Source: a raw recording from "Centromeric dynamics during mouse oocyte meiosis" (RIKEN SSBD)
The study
The collection consists of time-lapses of mouse oocytes in meiosis, on SUMO, PIAS ligases, Sgo2 and PP2A at centromeres, and on centromeric cohesion.

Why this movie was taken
It is one of several recordings of oocytes expressing mNeonGreen-PIAS(dn)-Rec8f-CENP-C, dominant-negative PIAS tethered to kinetochores through what is, by its name, a cleavable Rec8 fragment. A companion set uses a version named non-cleavable. This movie was not chosen for what it shows and may be uneventful. Left panel: fluorescence, green for the mNeonGreen fusion and magenta for H2B-mCherry (chromosomes), as a maximum projection of 10 planes 2.6 µm apart, so depth is lost. Right panel: transmitted light, middle plane only. Scale 0.119 µm per pixel, field about 30 µm. There are 147 frames about 6.02 min apart, from 0 to 879 min; the meiotic stage at the first frame is not recorded. Eight frames are missing and black. Jumps of the whole field are probably the microscope re-centring. Images are smoothed (gamma 0.8) with one fixed contrast per channel, so a weak channel can show mostly background; bleaching is uncorrected.
Question the movie was meant to answer (inferred from the record): where is the tethered fusion over time, and how do the chromosomes behave in an oocyte expressing it?

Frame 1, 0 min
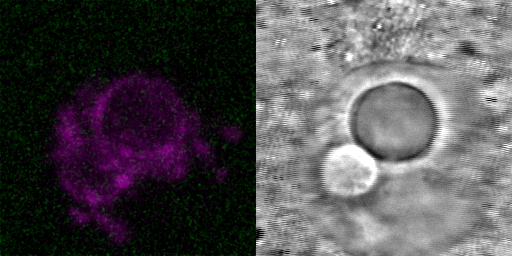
This mouse oocyte is still in prophase I, with its germinal vesicle (nucleus) intact; one frame cannot tell stable arrest from imminent resumption. Transmitted light shows part of the nuclear boundary and a smooth nucleolus about 10 µm across. H2B-mCherry-labelled chromatin forms a partial rim around the nucleolus, while the rest lies in diffuse strands and clumps, so the bivalents have not condensed into separate bodies. Chromatin also skirts a smaller, brighter sphere, probably a second nucleolus-like body or a vacuole.

In mouse oocytes generally, Cdk1 activation ends prophase arrest: the envelope breaks down, chromosomes condense and a spindle aligns the bivalents. At anaphase I, separase cleaves Rec8 cohesin along the arms, while Sgo2-PP2A protects pericentromeric Rec8, keeping sister chromatids paired until meiosis II. Rec8 at the kinetochore itself is protected only briefly and is lost after telophase I (PMC8629431).

The experiment puts dominant-negative PIAS at kinetochores through CENP-C, presumably to disturb local SUMO signalling. The Rec8 linker should let separase cut PIAS free around or after anaphase I, so the mNeonGreen signal would be expected to leave kinetochores then, if PIAS carries the tag.

No mNeonGreen foci stand out from the background speckle. The fusion may be scarce, not yet made, or too dispersed over decondensed chromatin to detect; its absence from centromeres cannot be concluded.

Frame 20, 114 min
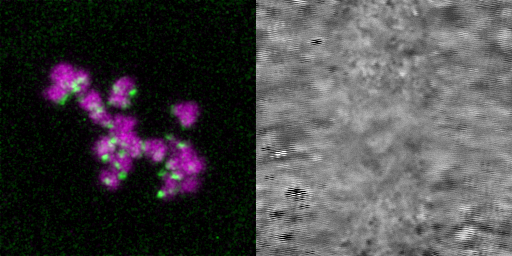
The oocyte has resumed meiosis and entered prometaphase I. At 18 min the germinal vesicle is still outlined, with chromatin in long threads around a fading nucleolus; by 24 min the nuclear boundary is gone, only a small nucleolar remnant is left and the chromatin has drawn together into clumps. Since breakdown came so soon, the oocyte was probably already leaving arrest at 0 min rather than stably arrested.

The first weak mNeonGreen foci appear at 24 min, clustered on the clumps, probably where several centromeres share pericentromeric heterochromatin, and they more than double in brightness by about 60–78 min. Companion oocytes likewise gain foci only as the envelope breaks down, so a cytoplasmic pool probably reaches the kinetochores then and keeps loading, though compaction concentrating a dim signal could contribute.

By 78 min the bivalents have spread apart, several carrying foci at opposite ends, as expected for homologous centromeres on telocentric mouse chromosomes. By 114 min most have gathered into an irregular chain with no metaphase plate, probably through early spindle forces (the spindle is unlabelled). The fusion remains on kinetochores, consistent with an uncut linker before anaphase.

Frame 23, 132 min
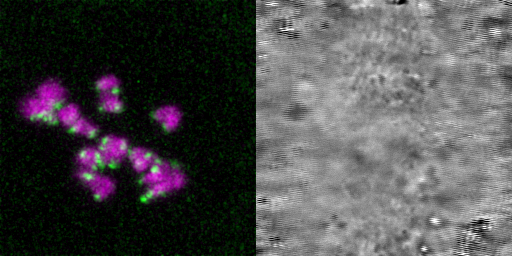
The oocyte is still in prometaphase I, and its bivalents keep being rearranged without settling into a plate. By 120 min the chain described at 114 min has opened into separate bodies and small groups, so that link was loose, or partly an overlap in projection. One outlying bivalent lies against a large cluster at 120 min and is clear of it again by 126 min. Another outlying body turns and lengthens into two lobes by 132 min. It carries four mNeonGreen foci, two on each lobe, so it is probably two bivalents lying against each other rather than one being stretched.

Many mNeonGreen foci, notably on the outer clusters and the isolated outlying bivalent, lie on the side facing the middle of the group. This suggests kinetochores drawn toward a central microtubule mass while the arms point outward, as in early mouse oocyte spindles generally, but the spindle is unlabelled and depth is lost.

The fusion stays at kinetochores. Individual foci brighten and fade between frames, probably as they move between the widely spaced planes, so this is not evidence of linker cleavage.

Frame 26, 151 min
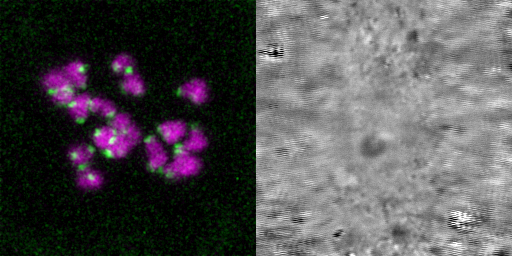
The oocyte remains in prometaphase I, and its bivalents are dispersing locally rather than congressing. The compact group at one side loosens: a dimmer body emerges on its outer flank by 144 min, and by 151 min at least four bodies surround a small gap. The neighbouring pair moves off the central cluster and its two bodies draw apart, while the central group packs closer.

Kinetochores in the opened group mostly face its own gap, and a focus in the opposite outer cluster now points away from the centre. This weakens my earlier idea of one central microtubule mass; several local contacts, or centromeres still associated through heterochromatin, are also possible.

The outlying two-lobed body is coming apart as well. Its lobes narrow to a slight contact by 151 min, and through 138–144 min each carries its own pair of mNeonGreen foci, as expected for two neighbouring bivalents separating, not for homologs of one bivalent parting. Homolog separation would also be early, only about two hours after envelope breakdown. The fusion remains at kinetochores, with no sign of linker cleavage.

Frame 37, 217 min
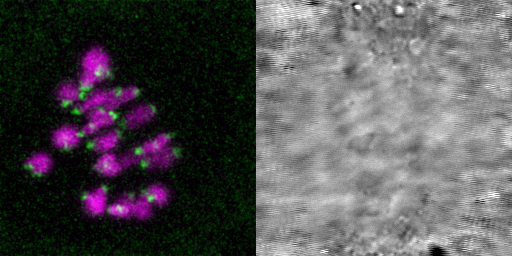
The spindle has probably become bipolar, and the bivalents are starting to bi-orient. From 151 to 181 min the clusters mostly loosen into separate bivalents. One is drawn out by 163 min into a tapered end tipped by an mNeonGreen focus, and keeps that shape, as if pulled at its kinetochore.

By 205 min two bivalents are stretched along a similar axis with foci at opposite ends. By 217 min several lie nearly parallel, in a loose band running across that axis. A shared direction of stretch suggests homologous kinetochores pulled toward opposite poles, with chiasmata resisting. In mouse oocytes generally, bipolarity emerges at about this time, some three hours after envelope breakdown. The unlabelled spindle remains inferred.

Congression is incomplete: one bivalent sits apart with its foci facing away from the band, probably near a pole, and another group lies beyond the band's end. Foci persist on stretched bivalents, so tension has not removed the fusion and nothing indicates linker cleavage.

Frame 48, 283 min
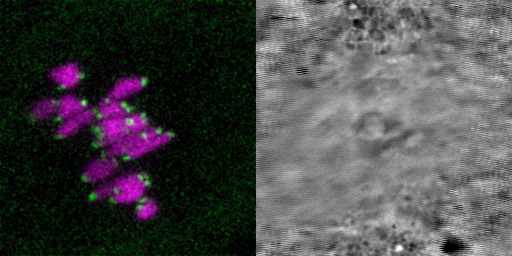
The oocyte now has a clearly bipolar force axis and is in late prometaphase I, with many bivalents apparently bi-oriented but congression still unfinished. By 229 min most form a row of parallel, stretched bodies, many with mNeonGreen foci at opposite ends, as expected for homologous kinetochores under tension with chiasmata resisting.

Outlying bivalents support the inferred spindle. One lies on one side of the band through 241 min, one on the opposite side at 253 and 259 min, and one back on the first side at 271 min; none is separate by 283 min. These sites lie along the stretch axis, probably near the two poles. One bivalent may be shuttling, or different ones exchanging, as kinetochore attachments are lost and remade; the sampling cannot distinguish these.

A second stray body apparently joins the band by 253 min. Several stretched bivalents remain displaced toward one pole, so no tight plate forms. Homologs have not separated, and the fusion persists on kinetochores without evidence of linker cleavage.

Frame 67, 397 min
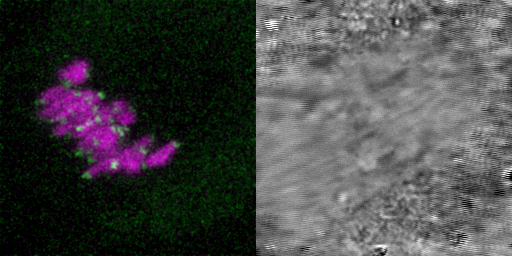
The oocyte has gathered its bivalents into a more continuous metaphase-like band, but the alignment is not held. At 289 min a stray body still lies well out toward one pole; it is no longer separate at 295 min, and by 337 min the groups have closed into a row of parallel, stretched bivalents, several with mNeonGreen foci at opposite ends, as expected for bi-oriented homologs held by chiasmata. Transmitted light shows an organelle-poor zone with faint striations along the same axis, supporting the inferred spindle.

From 361 min the row becomes uneven. One body protrudes on one side, a dim one lies well clear on that side at 379 min, and none is so far out at 397 min. Probably a bivalent lost and regained a stable attachment, although identity and depth are unresolved. Two slender bodies at one end of the band are offset toward opposite poles. At 385 min one has a focus at each end, so they are more likely two misaligned bivalents than the separated homologs of one, though projection leaves some doubt.

There is no general anaphase about six hours after envelope breakdown, which is not yet late for mouse oocytes. Foci have dimmed gradually, by roughly a third since 283 min, while H2B-mCherry stays steady. Oocytes with the non-cleavable fusion fade similarly before anaphase, so bleaching or turnover explains this better than linker cleavage.

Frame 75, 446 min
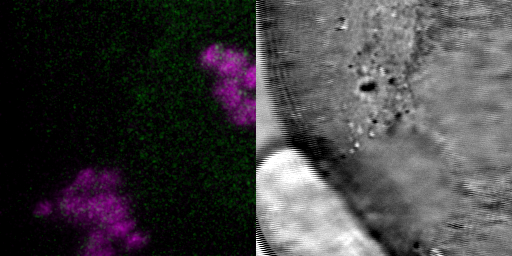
The oocyte has entered anaphase I about seven hours after envelope breakdown. From 403 to 433 min its bivalents stayed in a thick, uneven band, with no clear segregation. By 440 min two chromosome sets have pulled apart along the stretch axis, with several bodies still between them, so separation is not fully synchronous. By 446 min none lies between, and the sets are roughly 22 µm apart in projection, though both are cropped. Such an abrupt split probably reflects separase cutting arm Rec8 and releasing the chiasmata.

mNeonGreen foci still mark kinetochores at 433 min. At 440 min they are clear on the leading side of the inner set but weaker on the outer one. By 446 min faint foci remain on the inner set and little is distinct on the outer. H2B-mCherry on the outer set and the diffuse mNeonGreen of the field dim at the same moment, so much of this drop is probably optical as the field and depth change; it does not show linker cleavage.

The outer set lies at the oocyte edge, suggesting the spindle is near the cortex; polar-body formation is not clear. The two slender bodies had rejoined the band by 403 min, as misaligned bivalents would.

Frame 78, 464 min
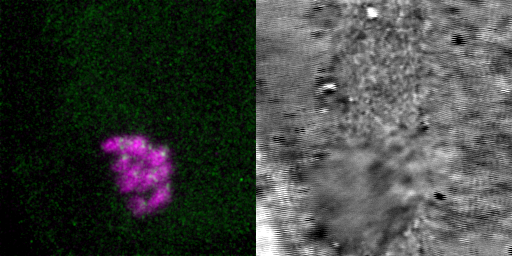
The oocyte is in late anaphase I or early telophase I, with homologs now in two sets. Their separation grows from about 22 µm to at least 27 µm between 446 and 452 min. The outer set then leaves the field, probably as the microscope follows the inner one. By 452 min the outer set projects beyond the oocyte's visible edge, over a smooth pale region. This suggests polar-body protrusion, although it could be overlap at another depth; no completed division is visible.

The inner chromosomes draw together but remain condensed as distinct bodies, with no sign of nuclear reformation, as expected for an oocyte passing directly toward meiosis II.

mNeonGreen foci are distinct on both sets at 452 min and persist on the inner set at 464 min, so anaphase has not stripped the fusion from kinetochores. They look weaker than just before anaphase, so cleavage may be partial, but depth and the gradual fading already under way in metaphase could also account for it. In mouse oocytes Rec8 close to kinetochores is itself shielded by Sgo2 until after telophase I (PMC8629431), so a linker held there may be cut late. Newly made fusion is another possible source.

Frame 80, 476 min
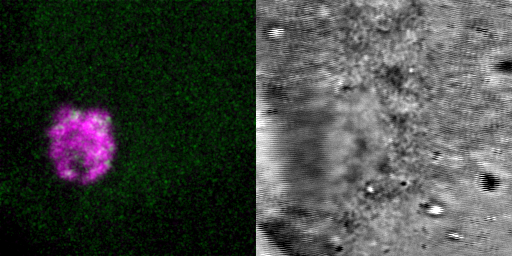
The oocyte remains in telophase I, and its retained chromosomes are packing into a rounder mass rather than rebuilding a nucleus. At 464 min the inner set was an irregular group with one projecting body. By 470 min that projection has been drawn in, and by 476 min the chromosomes form a near-ring around a small chromatin-poor gap, with blurred boundaries between them. The set still spans about 8 by 10 µm, so it has been rearranged more than compacted. Mouse chromosomes often ring the spindle pole at this stage, but the set may also have tilted toward a face-on view.

The set lies within a smooth, organelle-poor zone near the oocyte edge, probably spindle remnant and surrounding cytoplasm. The outer set remains out of view, so cytokinesis cannot be judged.

Weak mNeonGreen foci persist, many along the rim, more than half an hour after anaphase was first seen. This supports incomplete release of the fusion, although newly made fusion could replace cleaved molecules.

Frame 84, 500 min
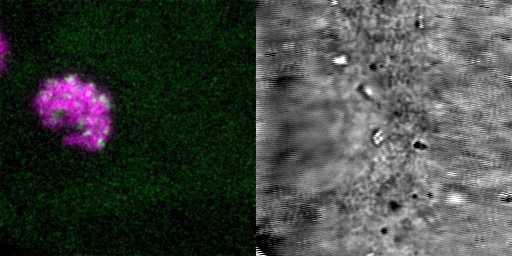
The oocyte is still in telophase I or moving toward meiosis II, and its retained chromosomes reorganise without decondensing or forming a nucleus. The near-ring persists through 482 min, starts to open on one flank by 488 min and is a clear horseshoe by 500 min, still about 9 µm across. Chromosomes may be shifting around a spindle pole as the anaphase spindle is remodelled, although rotation of the whole set could also expose the gap.

A second H2B-mCherry-labelled mass enters at the field edge at 500 min, probably the outer set. Its visible part lies only about 11 µm from the retained set's centre, against the at least 27 µm between sets at 452 min. Spindle shortening or tilting could bring the sets closer in projection; no membrane is visible between them to show cytokinesis.

mNeonGreen foci are clearer than at 476 min, especially along the convex rim and beside the gap. This further weakens complete linker cleavage, though changed depth or newly made fusion may explain the brightness.

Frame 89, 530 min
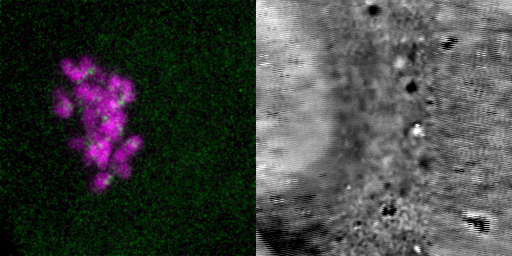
The oocyte is entering prometaphase II, its retained chromosomes individualising straight from the telophase cluster without forming a nucleus, as expected when Cdk1 activity rises again. The horseshoe opens into an arc by 512 min and a bar about 14 µm long by 524 min. Its lengthening argues against rotation alone, so the set was probably unfolding. Within the next 6 min it breaks into separate bodies, probably as the clustered chromosomes stop adhering to one another and new spindle microtubules pull on kinetochores; the spindle is unlabelled.

Some bodies, including one at the margin, appear two-lobed with an mNeonGreen focus near the junction. This fits sister chromatids still paired by protected centromeric Rec8, but projection cannot exclude some single chromatids.

The outer set looks smooth and rounded at 518 min, over a pale region whose curved boundary is obvious by 530 min, strengthening the case for a polar body. Foci at 506–512 min are about as bright as those just before anaphase, more than an hour after homologs separated. H2B-mCherry is also brighter and packing may overlay kinetochores, but complete release of the fusion is hard to reconcile with this. Foci are fainter, though still present, as the set opens at 530 min.

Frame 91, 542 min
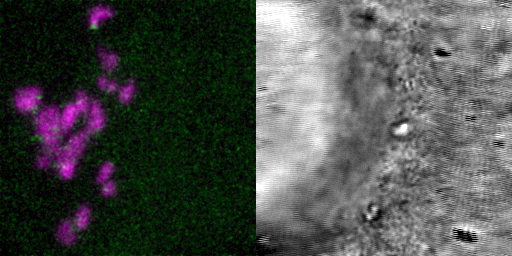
The oocyte is in an unstable prometaphase II, scattering its chromosomes rather than gathering them on a new spindle. They spanned about 16 µm at 530 min, 23 µm at 536 min and 28 µm at 542 min, with bodies peeling off both ends and a looser central group still together. Such fast, outward movement suggests active pulling or pushing by microtubules before stable attachment, although a disorganised spindle is equally possible. A similar scatter follows telophase I in companion oocytes with either the cleavable or the non-cleavable fusion, so it does not depend on cutting the linker. The uppermost body may also have come from the outer set, which is otherwise out of view.

Several outliers are two-lobed. At 536 min one pair has mNeonGreen foci between its bodies, and it remains close together at 542 min, as expected for sister chromatids joined at centromeres. Small single bodies could be separated sisters, the likely outcome if centromeric Rec8 is lost early, but a pair seen end-on would look similar.

Foci are distinct at 536 min and somewhat fainter, but no fewer, at 542 min. Depth could explain this, so it does not show release of the fusion.

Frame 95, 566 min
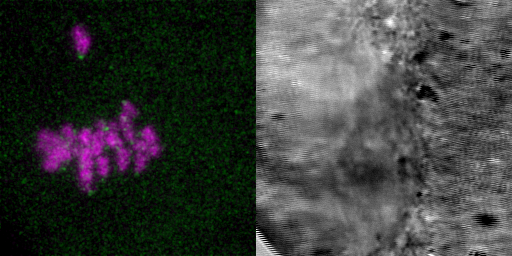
The oocyte is probably assembling a bipolar meiosis II spindle, because its scattered chromosomes are now congressing into a metaphase-like band. They remain dispersed at 548 min, gather into two neighbouring groups by 554 min and form a nearly continuous band about 15 µm long by 566 min. One body below the groups at 554 min is no longer separate by 560 min, so it probably joined the band. This weakens my suggestion at 542 min of a disorganised spindle, at least as a lasting state: the dispersal looks transient, and recovery is much faster than meiosis I congression, as expected since mouse oocytes rebuild a bipolar spindle within minutes of entering meiosis II (PMC7253481).

Alignment is incomplete. One body stays about 13 µm away with its mNeonGreen focus facing the band, perhaps as a chromosome near a pole, though an origin in the outer set remains possible. Some bodies lie across the band with foci at outward tips, but projection cannot separate paired sisters from single chromatids. Foci persist at 548–560 min and still mark kinetochores.

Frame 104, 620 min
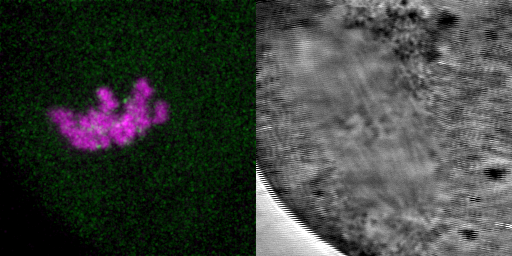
The oocyte now has a bipolar meiosis II spindle and holds its chromosomes in a metaphase II-like band, but not as a tight plate. Transmitted light supports the spindle: faint striations cross the band's long axis, clearest on one side at 584–590 min and on the other at 620 min, within an organelle-poor zone.

The outlying chromosome closes from about 13 µm to 8 µm from the band's centre between 566 and 572 min, drawn out along the spindle axis, and is no longer separate by 578 min. So direct an approach makes congression much likelier than loss from view, and weakens an outer-set origin. The band stays about 15 µm long while its members keep shifting. One body protrudes toward one pole at 584–590 min and is mostly drawn in by 602 min; by 614–620 min others project toward the opposite pole, and the band bows. Kinetochore attachments are probably still being corrected; tilt may add to the curve.

No second segregation occurs, so most sister chromatids are probably still paired, although single chromatids cannot be excluded. mNeonGreen foci persist, many inside the band, as expected for paired sister centromeres near the equator.

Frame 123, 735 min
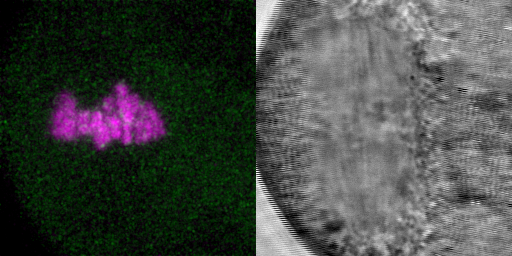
The oocyte is holding a metaphase II-like state, probably the arrest in which mouse eggs generally wait for fertilization, with Emi2 restraining the APC/C. Transmitted light now shows the inferred spindle more fully: faint striations run on both sides of the chromosome band, inside an organelle-poor zone lying along the cortex, with granular cytoplasm along its inner side.

The bow seen at 620 min is gone by 638 min, and the band is most even at 674 min, still about 14 µm long. Alignment is not locked, however. A small, dim body sits clear of the band toward one pole at 656 min and is no longer separate by 674 min; it could be a single chromatid or a chromosome only partly captured in depth. Other bodies project again at 716 and 735 min, so attachments probably remain labile.

No second segregation occurs, which suggests most sister chromatids remain paired. mNeonGreen foci are distinct within the band at 674 min but weaker at 735 min; bleaching or depth could explain this.

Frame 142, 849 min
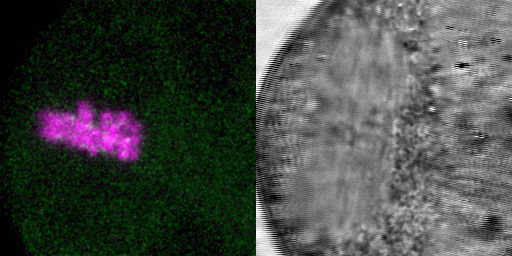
The egg is still holding its metaphase II-like arrest, nearly five hours after the band formed at 566 min, and chromosome alignment is being maintained by continuing adjustment. The band loosens at 753 min, with a body partly parted from one end and others projecting toward both poles. From 759 to 777 min a body at the end nearest the cortex rises progressively toward one pole, until only a narrow neck joins it to the band; it is drawn back in by 789 min. By 795 min the band is more compact, and it remains so at 849 min, about 13 µm long, while different bodies project and none is seen to break free.

Some projections may simply be chromosome arms, which can extend from centromeres held at the equator, so I probably leaned too heavily on labile attachments. The excursion at 777 min, however, looks like a whole chromosome being pulled and recaptured, and one of two slender projections at 813 min has an mNeonGreen focus near its tip, suggesting a poleward-displaced centromere or a single chromatid.

Spindle striations still span the organelle-poor zone parallel to the cortex. Sustained alignment without a second segregation argues against wholesale loss of sister cohesion. Weak foci remain within the band, so the dimming at 735 min was not complete loss of the fusion.

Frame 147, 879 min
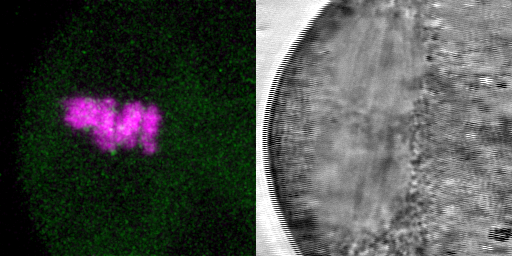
The egg ends the recording still in its metaphase II-like arrest, more than five hours after the band formed, with kinetochore attachments apparently still being adjusted. The band stays about 12–13 µm long, but chromosomes within it shift: grooves deepen from 867 min, and at 873 min a slender body aligned with the spindle is almost parted from the end nearest the cytoplasm. It stays beside the band at 879 min, so it has moved sideways rather than toward a pole; this could be one chromosome or several overlapping.

An mNeonGreen focus sits at the tip of a projection facing one pole at 873 and 879 min. Its persistence favours a displaced centromere, as suspected at 813 min, but cannot distinguish a misaligned chromosome from a single chromatid.

Spindle striations persist and no second segregation occurs, so most sister chromatids probably remain paired. Weak foci last to the end, still well above the cytoplasmic speckle. The fusion has dimmed since metaphase I, before anaphase began, but is never clearly lost from kinetochores. Sister kinetochores that sat together in meiosis I separate by metaphase II in mouse oocytes generally (PMC8629431), which alone would weaken each focus; with bleaching, depth and possible resynthesis, this leaves linker cleavage unresolved.

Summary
This mouse oocyte resumes meiosis and reaches a metaphase II-like arrest. The germinal vesicle is intact at 0 min and gone by 24 min, when chromatin has clumped and the first weak mNeonGreen foci appear. Bivalents shuffle until about 205–217 min, when parallel stretching with foci at opposite ends suggests that microtubules pull homologous kinetochores apart while chiasmata resist. They form an uneven band, with strays, until 433 min. By 440 min homologs are separating, as expected when separase cuts arm Rec8. One set moves outward, probably into a polar body.

The retained set packs into a near-ring by 476 min without rebuilding a nucleus, then individualises by 530 min. Its chromosomes scatter at 536–548 min and regroup into a band by 566 min; a last stray closes in and joins by 578 min. Striations later support a bipolar spindle along the cortex. The band persists to 879 min with continuing adjustments and no second segregation, as expected if most sister chromatids stay joined by protected centromeric cohesin.

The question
The movie answers partly. The fusion is undetected at 0 min, marks kinetochores from 24 min and stays there through meiosis I. Foci fade gradually from about 300 min, well before anaphase, while H2B-mCherry holds steady; companion oocytes with the non-cleavable fusion fade similarly, so this is not evidence of cleavage. Foci dip at 440–464 min, partly for optical reasons, but at 506–512 min are about as bright as just before anaphase. Fainter foci then last to 879 min. Complete loss is therefore not shown. Late fading could reflect delayed or partial cleavage, bleaching, depth or separation of sister kinetochores, and resynthesis could mask cleavage.

Chromosome behaviour is clearer: bivalents bi-orient, homologs separate at 440–446 min, and a metaphase II-like band holds from 566 min. Loose alignment and possible single chromatids cannot be attributed to the fusion without oocytes lacking it. Chromosomes were not counted, so aneuploidy is untested.

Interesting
1. Chromosomes spread from 16 to 28 µm between 530 and 542 min, then regroup by 566 min. Similar scatter is seen in a companion cleavable and a non-cleavable oocyte, so linker cutting is not its cause; it may be an ordinary step while the meiosis II spindle forms, or an effect of both fusions. Label microtubules and poles, and compare uninjected oocytes.

2. Diffuse mNeonGreen signal in the cytoplasm rises, but most of the rise comes before anaphase I, so release by separase cannot be its main cause. Continued translation, autofluorescence or the changing field and depth are likelier. Confidence is low. Measure whole-cell and kinetochore signal with the non-cleavable version, or photoconvert kinetochore fusion before anaphase.

3. A body swings out from the meiosis II band and returns at 759–789 min, and a focus sits on a poleward projection at 873–879 min, with a similar one at 813 min. These could mark misattached sister pairs or single chromatids, the latter implying local cohesion loss. The displacements are fairly secure, their identity is not. Use finer z-sections, kinetochore counts in chromosome spreads and centromeric Rec8 staining.

